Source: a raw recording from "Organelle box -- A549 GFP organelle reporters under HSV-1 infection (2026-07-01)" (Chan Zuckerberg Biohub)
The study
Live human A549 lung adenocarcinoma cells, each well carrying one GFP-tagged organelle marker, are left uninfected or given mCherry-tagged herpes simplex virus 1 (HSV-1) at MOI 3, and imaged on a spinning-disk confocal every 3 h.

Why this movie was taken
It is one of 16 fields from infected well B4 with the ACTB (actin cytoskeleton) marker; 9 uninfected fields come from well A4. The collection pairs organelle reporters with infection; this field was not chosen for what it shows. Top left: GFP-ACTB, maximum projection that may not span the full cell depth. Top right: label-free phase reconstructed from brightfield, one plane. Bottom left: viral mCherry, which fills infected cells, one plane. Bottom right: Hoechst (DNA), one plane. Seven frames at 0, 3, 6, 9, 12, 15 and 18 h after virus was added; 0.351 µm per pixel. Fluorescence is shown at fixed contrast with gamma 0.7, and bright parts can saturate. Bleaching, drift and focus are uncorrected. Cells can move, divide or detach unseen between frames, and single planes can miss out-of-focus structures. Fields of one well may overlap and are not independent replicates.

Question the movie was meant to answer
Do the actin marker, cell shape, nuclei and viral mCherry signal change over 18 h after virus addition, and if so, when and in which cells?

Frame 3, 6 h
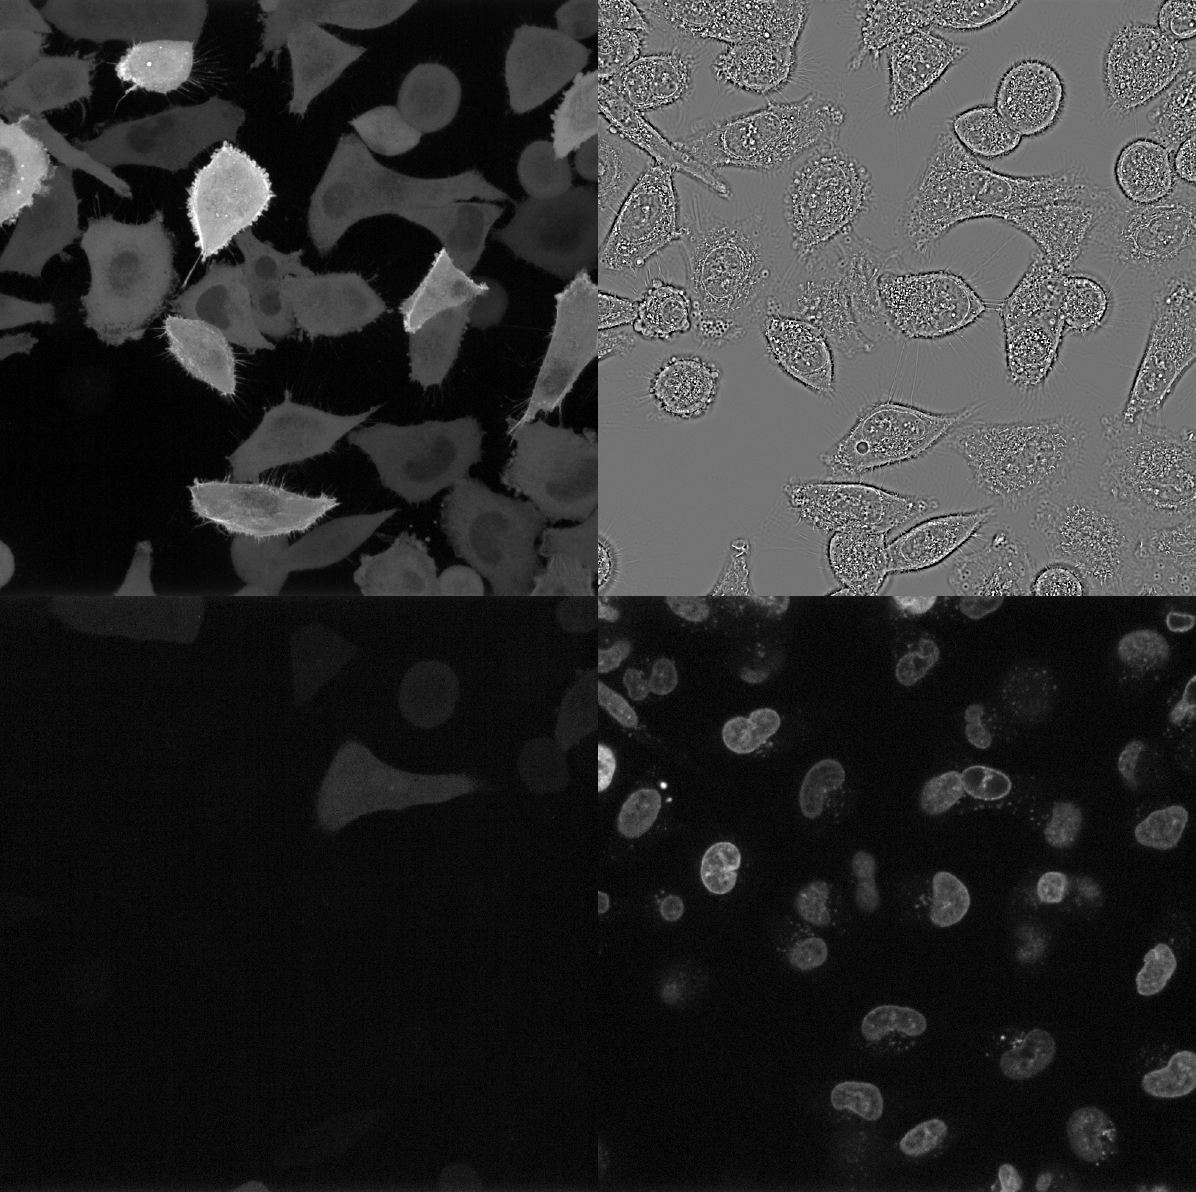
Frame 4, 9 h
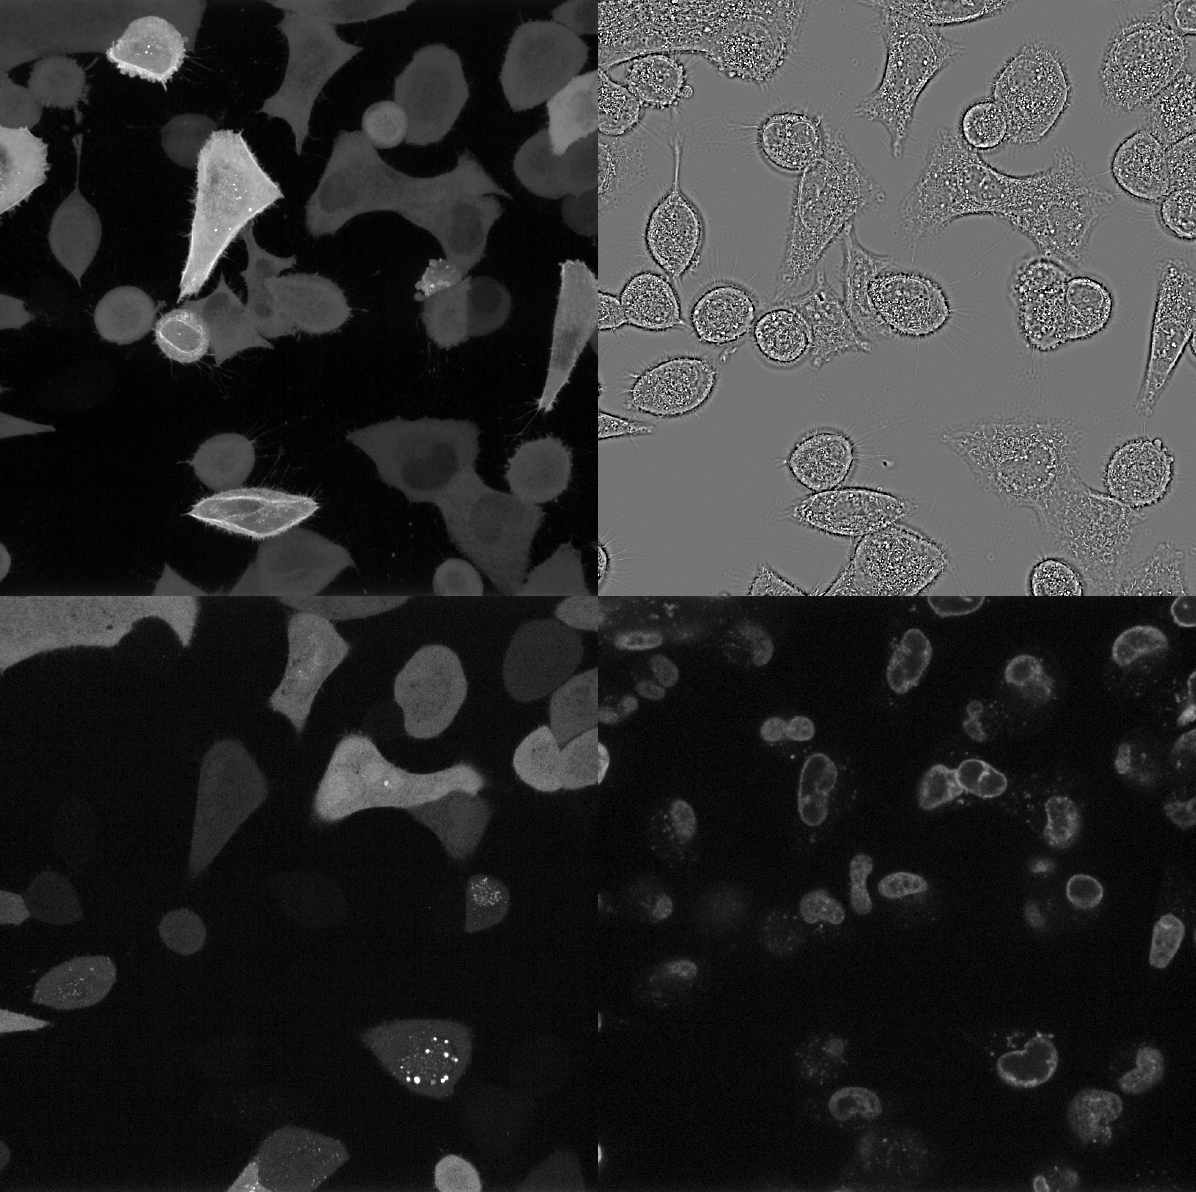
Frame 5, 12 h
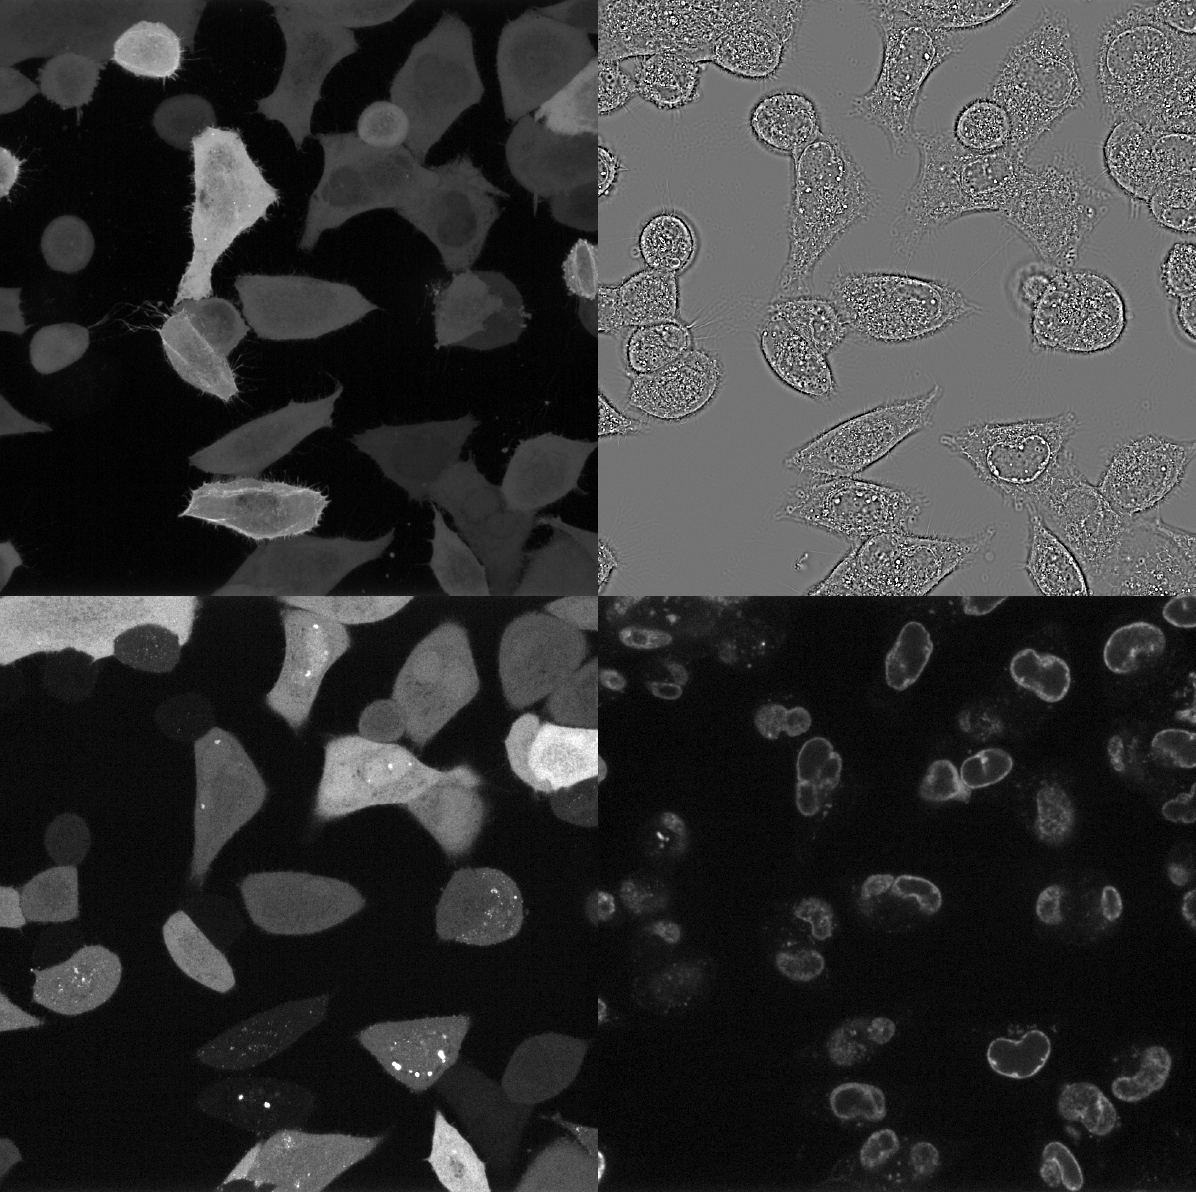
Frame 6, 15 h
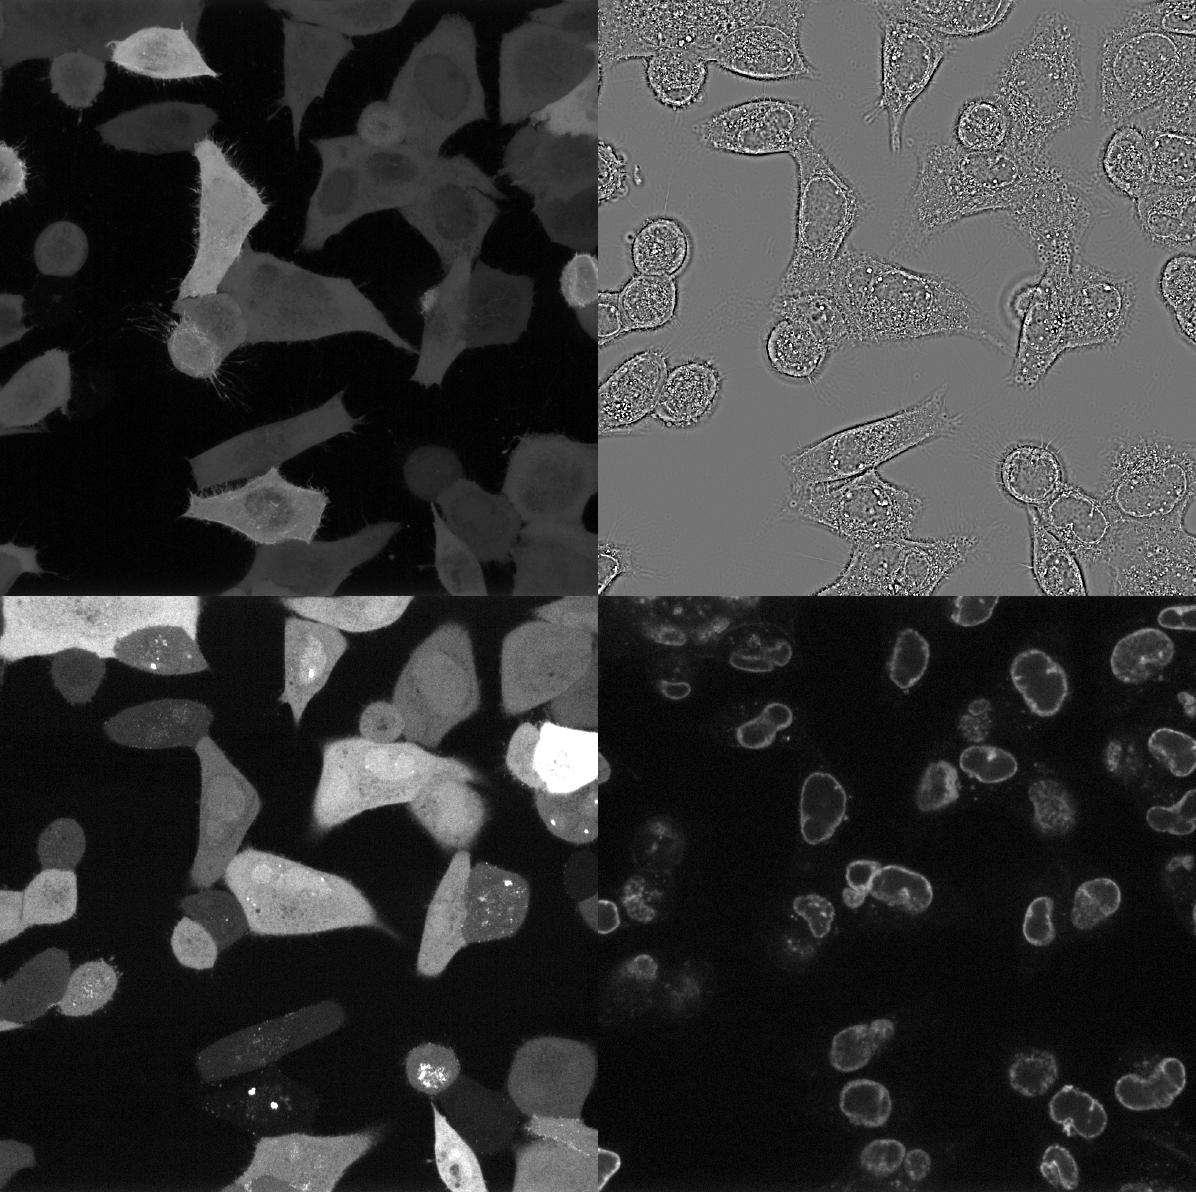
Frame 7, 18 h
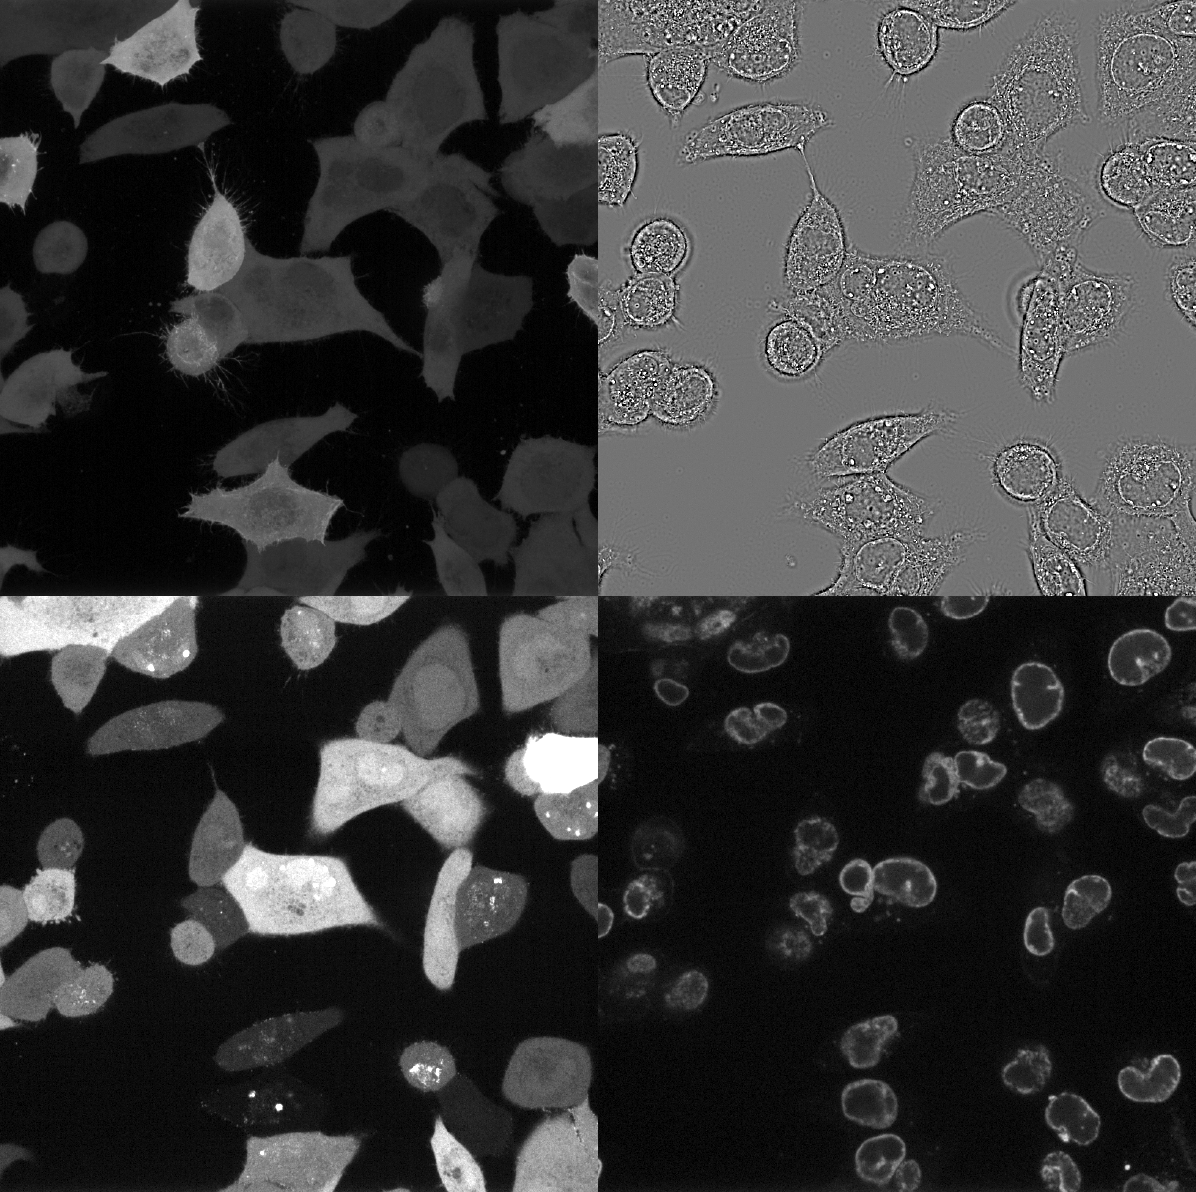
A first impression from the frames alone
Large mCherry puncta persist in cells whose diffuse mCherry stays low, an infection phenotype distinct from cytoplasm-filling cells. Frames: from 9 h one cell carries several large puncta over a faint background; by 12-18 h other dim cells show puncta, coarse in some and fine in the lens-shaped one. Many of the brightest cells are mainly diffuse, although a few puncta occur in moderately bright cells too. Puncta do not simply turn into strong diffuse signal over 9 h. Inference: these cells may sequester or degrade the viral protein, have a restricted infection, or hold uptaken material. If mCherry is fused to a structural protein, they could instead be assembly sites. The tag is not identified.

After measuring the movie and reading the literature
Viral mCherry spots lie mostly inside infected nuclei
In the four herpes-infected cells singled out here, 53 of 55 large bright spots of the virus's red label lie within the outline of the nucleus, and three of the four cells also fill with red over time, so they look more like viral protein clumps in ordinary infections than a separate kind of infection.

From 9 h, some cells in this HSV-1-infected field carry bright mCherry puncta that persist to 18 h. They are not autofluorescence or GFP crosstalk: the spot finder accepts none in 14 frames of two uninfected fields, and GFP is not raised at the spots.

Are these cells a separate, persistently dim class? Only one of the four named cells, the GFP-rich one, stays dim; the other three brighten, though two remain below the field median. In the other fields, 8 of 8 hand-picked punctate cells became bright and 4 lost all visible spots, so the transition occurs, at an unknown rate. Punctate cells number 24, 26 and 32 of 143 in the low, middle and high diffuse tertiles. Against this, punctate cells are dimmer than others at 18 h in three of four fields, and puncta-dominated cells are almost never bright. Test puncta were recovered in only 15-23% of the brightest cells at 15-18 h, against nearly all dim ones, so this trend cannot be separated from visibility. A distinct class is therefore not shown, nor wholly excluded.

The informative result is location. In the four named cells 53 of 55 large foci lie in the nuclear mask, and 91 of 101 across the main field. Because nuclei fill cell centres, the fair comparison is depth-matched: 88 of 93 seen against 72.2 expected. Many line the inner edge of hollow nuclei with chromatin pushed to the rim. This does not carry over cleanly: the other three fields have 72 of 183 large foci nuclear, and 59 of 148 against 51.0 expected in segmented cells. An unmasked multinucleate cell explains part of this; real cytoplasmic granules explain some of the rest. The claim is therefore limited to this field. All channels used for location are single planes, so projection did not create it, but foci just above a nucleus could be miscounted.

For these foci, nuclear location makes lysosomal storage or uptake unlikely, and hollow nuclei (inferred to be replication compartments) argue against an early block. What remains is the reader's last alternative, viral protein assembly sites or inclusions. The nearest opened paper is PMC3432071, where fluorescent VP26 forms nuclear aggregates in a time-, tag- and cell-type-dependent fraction of HSV-1-infected cells; VICE domains are the main rival (PMC2752995). The record never names the fusion, so mechanism is untested.

What is left as new is small: one live cell whose nuclear foci grow while its diffuse signal stays flat. Identifying the construct, then VP5, VP26, Hsc70 and LAMP1 staining with z-stacks, would settle it.

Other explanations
1. Other nuclear bodies (tegument or regulatory fusion, or misfolded product in VICE-type quality-control domains). For: same compartment; HSV-1 VICE domains take up a misfolded GFP. Against: VICE form by 3 h; these are seen from 9 h, though the label is barely detectable earlier. 0.35.
2. Lysosomal or autophagic storage. For: mCherry-type tags are used in lysosomes (abstracts); cytoplasmic granules and a ring-shaped vesicle, and a non-nuclear majority of large foci in two other fields. Against: 53 of 55 nuclear in the named cells. Main class in this field 0.07; a substantial class elsewhere 0.5.
3. Uptake of released virus or debris. For: specks outside cells. Against: nuclear location, nothing comparable at 0-3 h. 0.03 for large foci.
4. Restricted infection, a distinct low-diffuse state. For: GFP-rich cell flat at about 20; punctate cells dimmer at 18 h in three of four fields. Against: that cell's nucleus is hollow and its foci grow; three of the four named cells brighten; strong detection bias. 0.15 for that cell.
5. Artefact. Fluorescence outside GFP is single-plane, so no projection or averaging stacked the foci into nuclei, but foci just above or below a nucleus within the optical section could be miscounted. Saturation clips peaks and hides foci in bright cells; the 3 h interval hides transitions. Puncta being artefact 0.02; nuclear count inflated by overlap 0.15.

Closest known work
Nearest: PMC3432071 (opened). HSV-1 with fluorescent VP26. Same: fluorescent nuclear aggregates in infected nuclei, in only some cells, increasing with time (GFP-VP26: 25% of nuclei at 6 h, 70% at 10 h); host chromatin marginated; strength depends on tag and cell type; aggregates hold capsid proteins but often no capsids. Differs: mainly Vero and RPE cells, MOI 10, mostly fixed, known tags, mRFP the mildest; here tag unknown, live A549, cells followed. Left as new: only the description in live A549 cells and one cell whose foci grow while diffuse signal stays flat.
PMC2752995 (passages read): HSV-1 VICE nuclear domains hold misfolded protein; different marker, earlier onset.
PMC12716837 (passages read): eYFP-VP26 capsid puncta in nucleus and cytoplasm, gM-mCherry cytoplasmic puncta; cites different progression rates between cells; frozen U2OS cells, 16 h.
PMC5676043 (not opened): live cell-to-cell variability in HSV-1 gene expression; no puncta in the abstract.
PMC3931630 (not opened): mCherry tags in lysosomes; relevant to cytoplasmic granules.

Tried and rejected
First segmentation merged dim halos with cells and gave a negative correlation of spot number with diffuse level (rho -0.18 at 15 h, -0.34 at 18 h), which would favour the reader; rejected because halos were counted as dim cells, and not recomputed on the better segmentation. A first segmentation-free spot finder caught cell edges and gave only 27% nuclear vs about 21% shifted; replaced by one requiring uniform surroundings, checked by eye on 32 foci. Depth-matched control for all spots: 61% vs 51%, large 68% vs 53%. The shifted control exaggerates enrichment because nuclei fill cell centres; the depth-matched one is now given beside it. Foci recur between frames, so focus counts are not independent. Not possible here: construct identity, staining, z-stacks. Not opened: other infected wells (none listed) and four of six uninfected fields.

